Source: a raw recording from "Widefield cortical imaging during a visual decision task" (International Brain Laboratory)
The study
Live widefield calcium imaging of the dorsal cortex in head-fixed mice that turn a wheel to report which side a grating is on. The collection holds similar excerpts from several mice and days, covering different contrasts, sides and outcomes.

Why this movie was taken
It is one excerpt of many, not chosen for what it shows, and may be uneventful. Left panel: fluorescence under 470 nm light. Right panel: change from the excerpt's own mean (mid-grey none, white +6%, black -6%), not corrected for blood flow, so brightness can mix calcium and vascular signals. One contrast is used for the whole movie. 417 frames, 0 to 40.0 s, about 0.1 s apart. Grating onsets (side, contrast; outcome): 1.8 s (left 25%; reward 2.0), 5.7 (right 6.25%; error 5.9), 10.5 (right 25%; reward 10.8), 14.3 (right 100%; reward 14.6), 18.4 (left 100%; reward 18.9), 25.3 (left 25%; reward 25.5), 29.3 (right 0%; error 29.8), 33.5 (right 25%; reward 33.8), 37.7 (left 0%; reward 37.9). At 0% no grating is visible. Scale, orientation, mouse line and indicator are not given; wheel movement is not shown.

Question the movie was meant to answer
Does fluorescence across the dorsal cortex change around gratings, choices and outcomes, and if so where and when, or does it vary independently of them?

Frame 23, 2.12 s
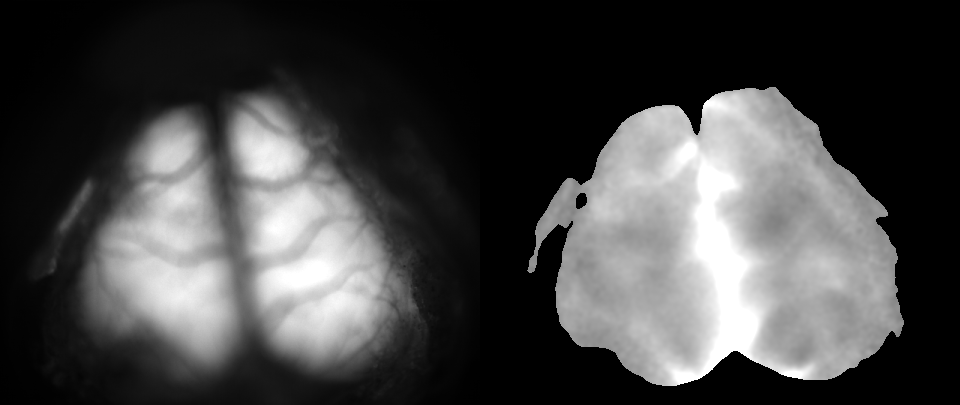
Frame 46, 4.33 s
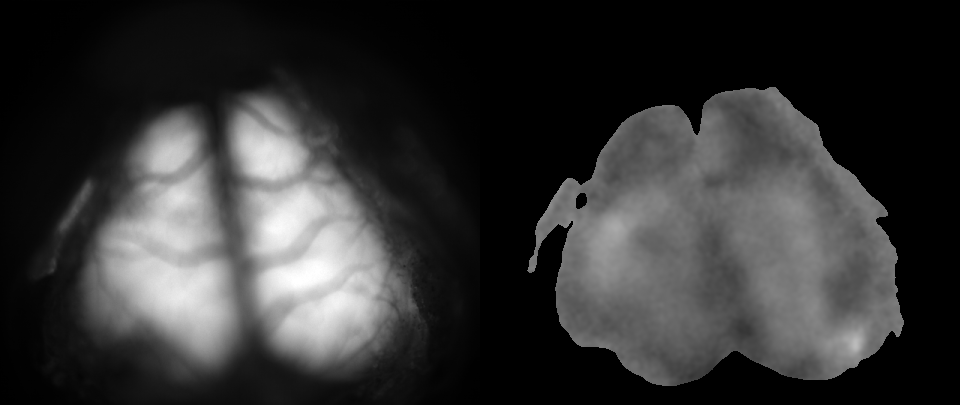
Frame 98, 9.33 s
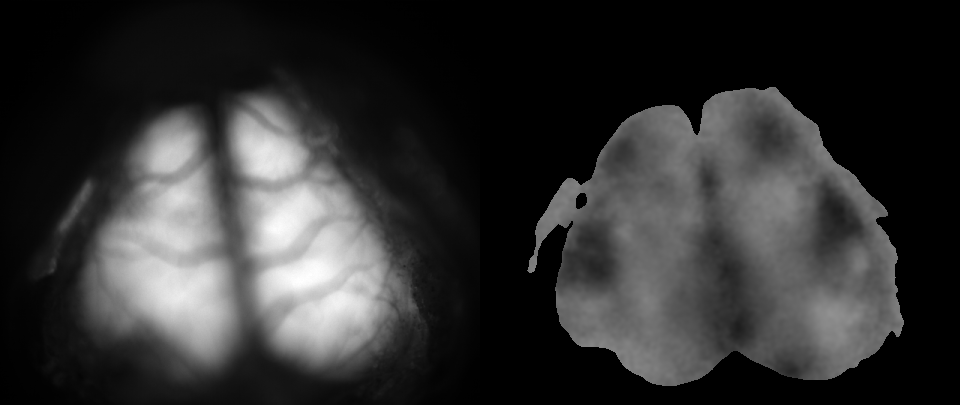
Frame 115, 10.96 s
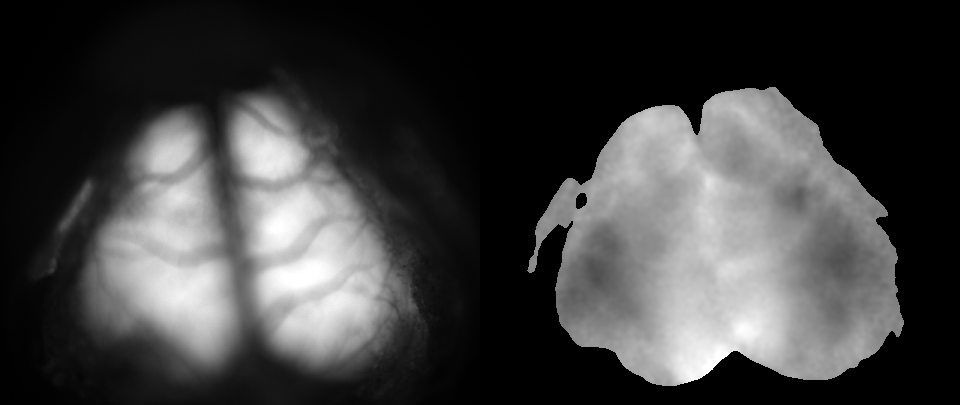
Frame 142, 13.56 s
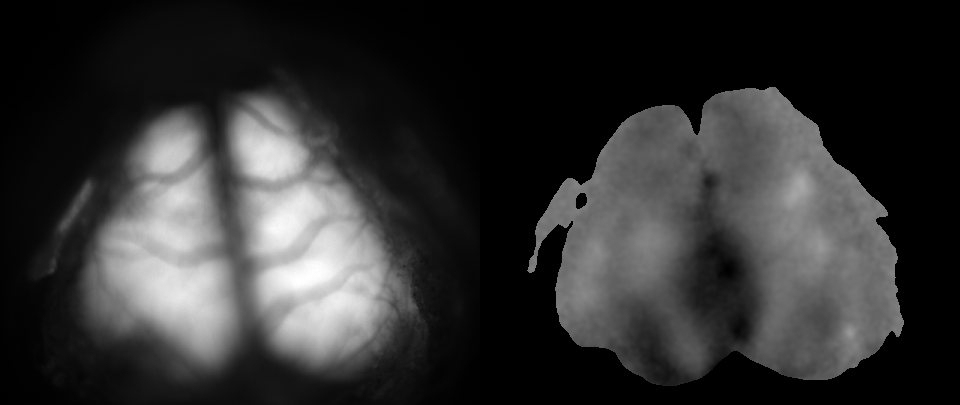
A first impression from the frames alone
Level of this visual patch before onset appears to match the side of the coming trial. Frames and notes: the patch is bright just before left trials (lateral back cortex at 1.73 s; clearly at 18.08-18.37, 25.10-25.19 and 37.60-37.69 s). It is dark, dim or near neutral before right trials (5.67, about 10.2-10.4, 14.33, 28.94-29.2 and about 33.1-33.3 s). The last left and one right trial have no visible grating, so the split cannot come from the picture. Established: in this task the side probability can be biased in blocks, and prior expectation is represented widely in cortex. Inference: the patch may carry expectation, or an eye or body posture that goes with it. The main weaknesses are nine trials, a pattern chosen after viewing, strong ongoing fluctuations and no blood correction.

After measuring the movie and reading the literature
Pre-grating visual-patch brightness matches side by chance
In one 40-second film a patch at the back of a mouse's cortex was on average brighter before four left trials than before five right trials, but so few trials picked out by eye cannot rule out chance, and five other films did not show it.

Not run, because the data are absent: the full-session regression with block prior, wheel and pupil, and blood correction. They are the decisive tests. Of those I could run, most came out against the claim.

What is seen: the posterior patch on the image right was above zero in the half second before 3 of 4 left trials and below zero before 5 of 5 right trials, a mean gap of 3.2 points, p=0.032 uncorrected. Only 2 of 4 left trials were bright throughout; the first turned positive only in the last frame before onset. The raw 470 nm panel shows the same gap, so display scaling did not make it. Subtracting the excerpt's mean cannot either, since it is one constant per pixel. Picking one excerpt of 40 s could.

Is it more than such fluctuations give? For: in the last 0.3 s, sliding the trace against the trials gives p=0.019, and the largest cortex-wide difference p=0.040. Against: p=0.084 by sliding for the half second first named, and a largest cortex-wide t at p=0.13-0.14. With correct trials only p=0.17; with slow change removed p=0.17; and in 29% of label shuffles some area or window splits at least as strongly. Earlier than 0.5 s the gap is smaller, and at 1-2 s it has the opposite sign.

Is it expectation? The patch was dark on both error trials, where the outcome implies a left report, and did not relate to choice, previous side or previous choice; nine trials leave these nulls weak. The side of a 0% trial could be foreseen only from a block, and none is evident (inference). The map is bilateral, and nearby areas split as well.

Does it repeat? In 0 of 5 other movies, 49 trials in all, nor at displaced positions. Pooled, -0.23 SD, p=0.49, while an added effect of the original size is found at p=0.0013; in the same mouse alone the test is too weak to exclude it.

What does recur is ordinary: motor patch below its mean before 48 of 58 trials, and higher afterwards on average in 6 of 6 movies, though only 4 of 9 trials in FD_14 05-24. The task asks for a still wheel for 400-700 ms before each grating.

The nearest paper opened, PMC12408363, already reports prior information in visual cortex before gratings, with controls against drift; nothing is left as new here. I judge chance alignment about 80% likely. What makes the patch fluctuate, and whether it is visual, is untested: the grating response did not separate sides.

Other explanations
1. Eye, pupil or posture that differed by side in this excerpt (about 10%). For: PMC12408363 links eye position to prior decoding in early visual areas; the L-R map is bilateral, as a state change would be. Against: no repeat. Untestable here: no video or wheel.
2. Side expectation in cortex (about 5%). For: prior is decodable in visual cortex in this task (PMC12408363). Against: no evident block in L R R R L L R R L, no link to choice or history, no repeat; FD_14 05-26, which resembles a left-to-right block change, d=-0.12 SD, p=0.84. Block labels were not available.
3. Late onset times, so the rise is a grating response (about 2%). Against: the rise leads by over 0.5 s at 18.4 and 25.3 s, and 37.7 s had no grating.
4. Blood flow as the cause of the fluctuation (about 3%). The L-R map is patch-shaped rather than vessel-shaped, but without a 405 nm channel it cannot be excluded.

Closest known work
PMC12408363 (opened, passages), nearest: same task, same pre-grating period; prior decodable in VISp, and widefield data used; related to eye position but not reduced to it. Differs: whole sessions, many animals, decoders. Nothing is left as new here.
PMC7758730 (opened, passages): wheel-task widefield; pre-stimulus 3-6 Hz power is globally lower before Choice than Miss, mean baseline slightly lower. Differs: engagement, not side.
PMC8324299 (opened, passages): wheel-task widefield with 0.3-0.7 s quiescence and pre-stimulus baseline subtracted; no side-dependent baseline in the passages read.
PMC8186564, PMC9671502, PMC11016285 (not opened, abstracts only): temporal expectation, pre-movement signals, arousal and movement.

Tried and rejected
Twelve traces x five windows, about 60 tests. Several others split too: patch minus global p=0.008 (last 0.3 s), patch minus opposite patch p=0.048 (last 0.3 s; 0.127 for 0.5 s), image-left medial visual p=0.016 and image-right motor p=0.016 with opposite sign (-1 to -0.5 s). Some speak for the claim, but in all they show how readily a split appears. Opposite visual patch by choice p=0.060 in the main movie and 0.062 in FD_14 05-26; patch by choice p=0.091 in FD_24, with the opposite sign to the main movie. Mean-subtraction adds one constant per pixel, so it cannot create a left-right difference; selecting the 40 s excerpt can. No contralateral grating response separated sides in the patch (+0.34 SD for both), so 'visual' rests on position. Discs in the other mice were placed by hand.

